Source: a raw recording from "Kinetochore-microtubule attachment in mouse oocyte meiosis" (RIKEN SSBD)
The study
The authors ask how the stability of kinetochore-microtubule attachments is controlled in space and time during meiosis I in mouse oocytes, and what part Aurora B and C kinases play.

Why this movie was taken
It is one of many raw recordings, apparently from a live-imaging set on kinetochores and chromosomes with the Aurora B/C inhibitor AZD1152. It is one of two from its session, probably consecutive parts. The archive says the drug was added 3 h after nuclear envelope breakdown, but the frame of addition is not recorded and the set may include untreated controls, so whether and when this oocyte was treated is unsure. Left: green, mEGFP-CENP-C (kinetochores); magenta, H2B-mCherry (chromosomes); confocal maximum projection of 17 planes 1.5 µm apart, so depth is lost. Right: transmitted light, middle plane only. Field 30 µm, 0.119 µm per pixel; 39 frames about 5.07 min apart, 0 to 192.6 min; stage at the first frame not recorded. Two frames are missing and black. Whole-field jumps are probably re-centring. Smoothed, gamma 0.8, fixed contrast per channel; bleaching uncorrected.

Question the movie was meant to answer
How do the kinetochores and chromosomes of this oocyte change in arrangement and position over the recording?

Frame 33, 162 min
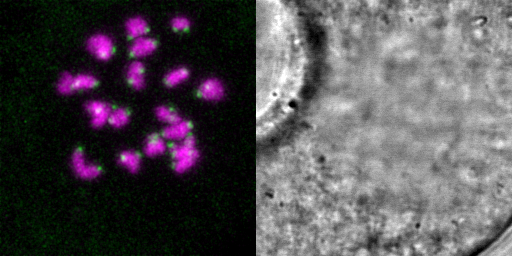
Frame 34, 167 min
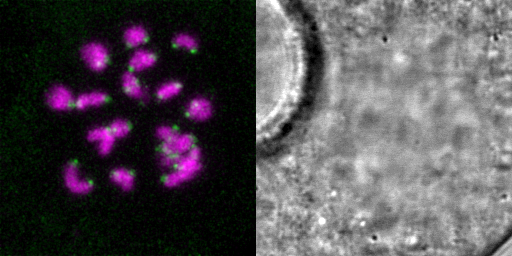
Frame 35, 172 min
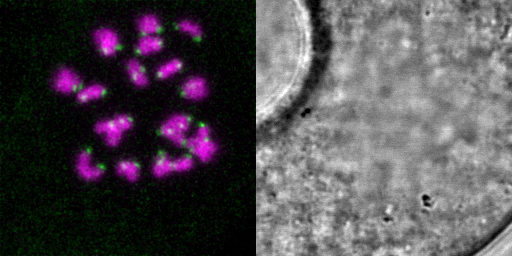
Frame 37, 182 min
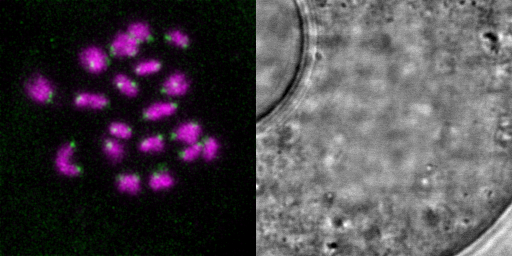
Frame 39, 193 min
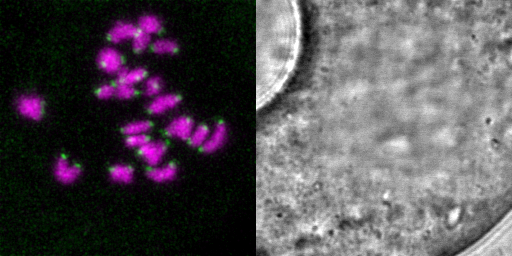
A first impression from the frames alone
Homologous kinetochores take up a shared orientation before the bivalents congress. Seen: by 177-182 min several interior bivalents carry CENP-C at opposite ends along roughly one direction while still scattered, and the array even widens. The band narrows only by 193 min, and by then one traced bivalent already had foci about 4.4 µm apart at 188 min. Inference: opposed attachment along a common axis probably comes first and drives gathering, instead of gathering at a belt coming first and biorientation following. The change from an array dispersed for over 100 min to a band within about 10 min looks switch-like. That could mark when spindle poles become functional or attachments become stable, which is the study's subject. Tilt in depth and the small number of traced pairs limit this.

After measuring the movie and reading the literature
Shared chromosome direction; what comes first stays open
In a mouse egg cell, the attachment points of many paired chromosomes come to point along one shared direction by the last 15 minutes of a three-hour film, about when the group begins to tighten, but flat images do not show whether pointing or gathering comes first for each pair, or whether one drives the other.

In mouse oocyte meiosis I, each homologous pair must turn so its kinetochores face opposite poles. The first reader saw interior bivalents pointing one way while still scattered, and proposed that alignment comes first, drives gathering and acts like a switch.

The tests this needs come first. Order for each bivalent was tried with linked objects: 1 of 7 tracks in this movie aligned first, 1 did both in the same frame, 5 were undetermined, as were 12 of 12 in L18. Depth tracking and spindle-pole timing cannot be run on a projection without a microtubule label. Cause is therefore untested.

What is seen is a shared direction: R is 0.68-0.87 with p<0.01 in 4 of 4 frames from 177 min, against 0 of 10 frames with p<0.05 in frames 18-27. Chromatin shape agrees loosely. Mean pair separation rises in the last two frames, from about 2.3 to 2.9 µm.

Narrowing is fragile. With all bivalents included there is none. Removing the two farthest by rule, width is 3.4-3.8 µm at 137-162 min, 4.5-4.0 at 167-177 and 3.2 at 193. So the reader's widening can be found, but the array was about as narrow before it. Only the final frame is the narrowest, by 6% against frame 28.

L18 is the only other testable oocyte of three movies opened. Its narrowing at 162-183 min survives every exclusion and goes with stretch, though on 3-6 pairs. The earlier shared axis passes in just 5 of 12 frames. Group alignment before tightening is thus shown partly in one further oocyte, not in general.

Aligned bivalents lie closer to the middle in frames 36-39, but without two outliers this is weak (19 of 24, 11 of 19, 5 of 12; p 0.048, repeated observations), and absent earlier and in L18. Neither order is proven.

Projection could have produced part of it. In AZD_2_L6 an axial array turns into a scattered rosette as kinetochore pairs foreshorten. The axis here also turns about 40 degrees.

The likeliest account (inference, about 65%) is ordinary, probably untreated prometaphase: a spindle becoming bipolar orients bivalents gradually, then stretches them and tightens the band. The nearest paper opened, PMC12457643, describes belt formation, then stretching and plate alignment; PMC12214816 places bipolarisation before stable attachment. The source paper's text was unavailable. What remains new is at most a projected measure of the common axis in two oocytes.

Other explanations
1. First reader: alignment comes first and drives gathering. For: group alignment precedes clear narrowing in L18 (5 of 12 frames) and precedes frame 39 in main. Against or missing: linked objects gave 1 align-first, 0 near-first, 1 same-frame, 5 undetermined of 7 in main, and 12 of 12 undetermined in L18. Order by bivalent is therefore undecided. About 15%.
2. Projection and whole-spindle rotation make the scatter, apparent axis and narrowing. For: in AZD_2_L6 an axial array (frame 15, R 0.97, separation 2.2 µm) becomes a scattered rosette with no pair wider than 1.5 µm (frames 20-21); the axis in main turns about 40 deg in frames 28-36. Against: L18's stretch to 3.5 µm and persistent band. As the main cause, about 18%; as a contributor, likely.
3. Pairing or segmentation noise: the same code gives low R early, and H2B shape roughly agrees. About 2%.

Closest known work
Nearest opened: PMC12457643 (passages read), same system and laboratory; bipolar sorting in a spherical spindle lets chromosomes congress to the rim of the future equator (prometaphase belt), then elongation stretches homologues and they align; inner ones stretch earlier. Same: late stretching with band formation, inner bivalents leading. Differs: congression to the belt comes first, with microtubules and 3D. Left as new: at most a projected, group-level measure of the common axis.
PMC12214816 (passages read): spindle bipolarisation before stable attachment; no bivalent-axis measure seen.
PMC10329006 (passages read): C. elegans, 3D; orientation coupled to bipolarisation; different organism.
PMC6063951 (passages read): mouse bivalent orientation over time; no ordering against congression seen.
PMC5832872 (passages read): mitotic rosette; analogy only.
Kitajima 2011 Cell, cited by these, was not opened; PMC11520954 is unavailable.

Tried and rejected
My earlier statement that the widening is only two drifting bivalents: rule-based exclusion keeps a widening at frames 34-36. My earlier strong link between equator position and alignment: reduced to p 0.048 without the two outliers. Full-array widths: no narrowing. Min/max width ratio as a belt test: within nulls. H2B shape alone: few elongated objects. Automatic pairing in L18 fails after frame 37 as bivalents merge. Per-bivalent ordering from projected tracks: mostly undetermined, and axis distance from a projected median is only a rough equator. Frame p values treat pairs as independent and are not corrected for many frames. Not runnable here: 3D pair tracking and spindle-pole timing.

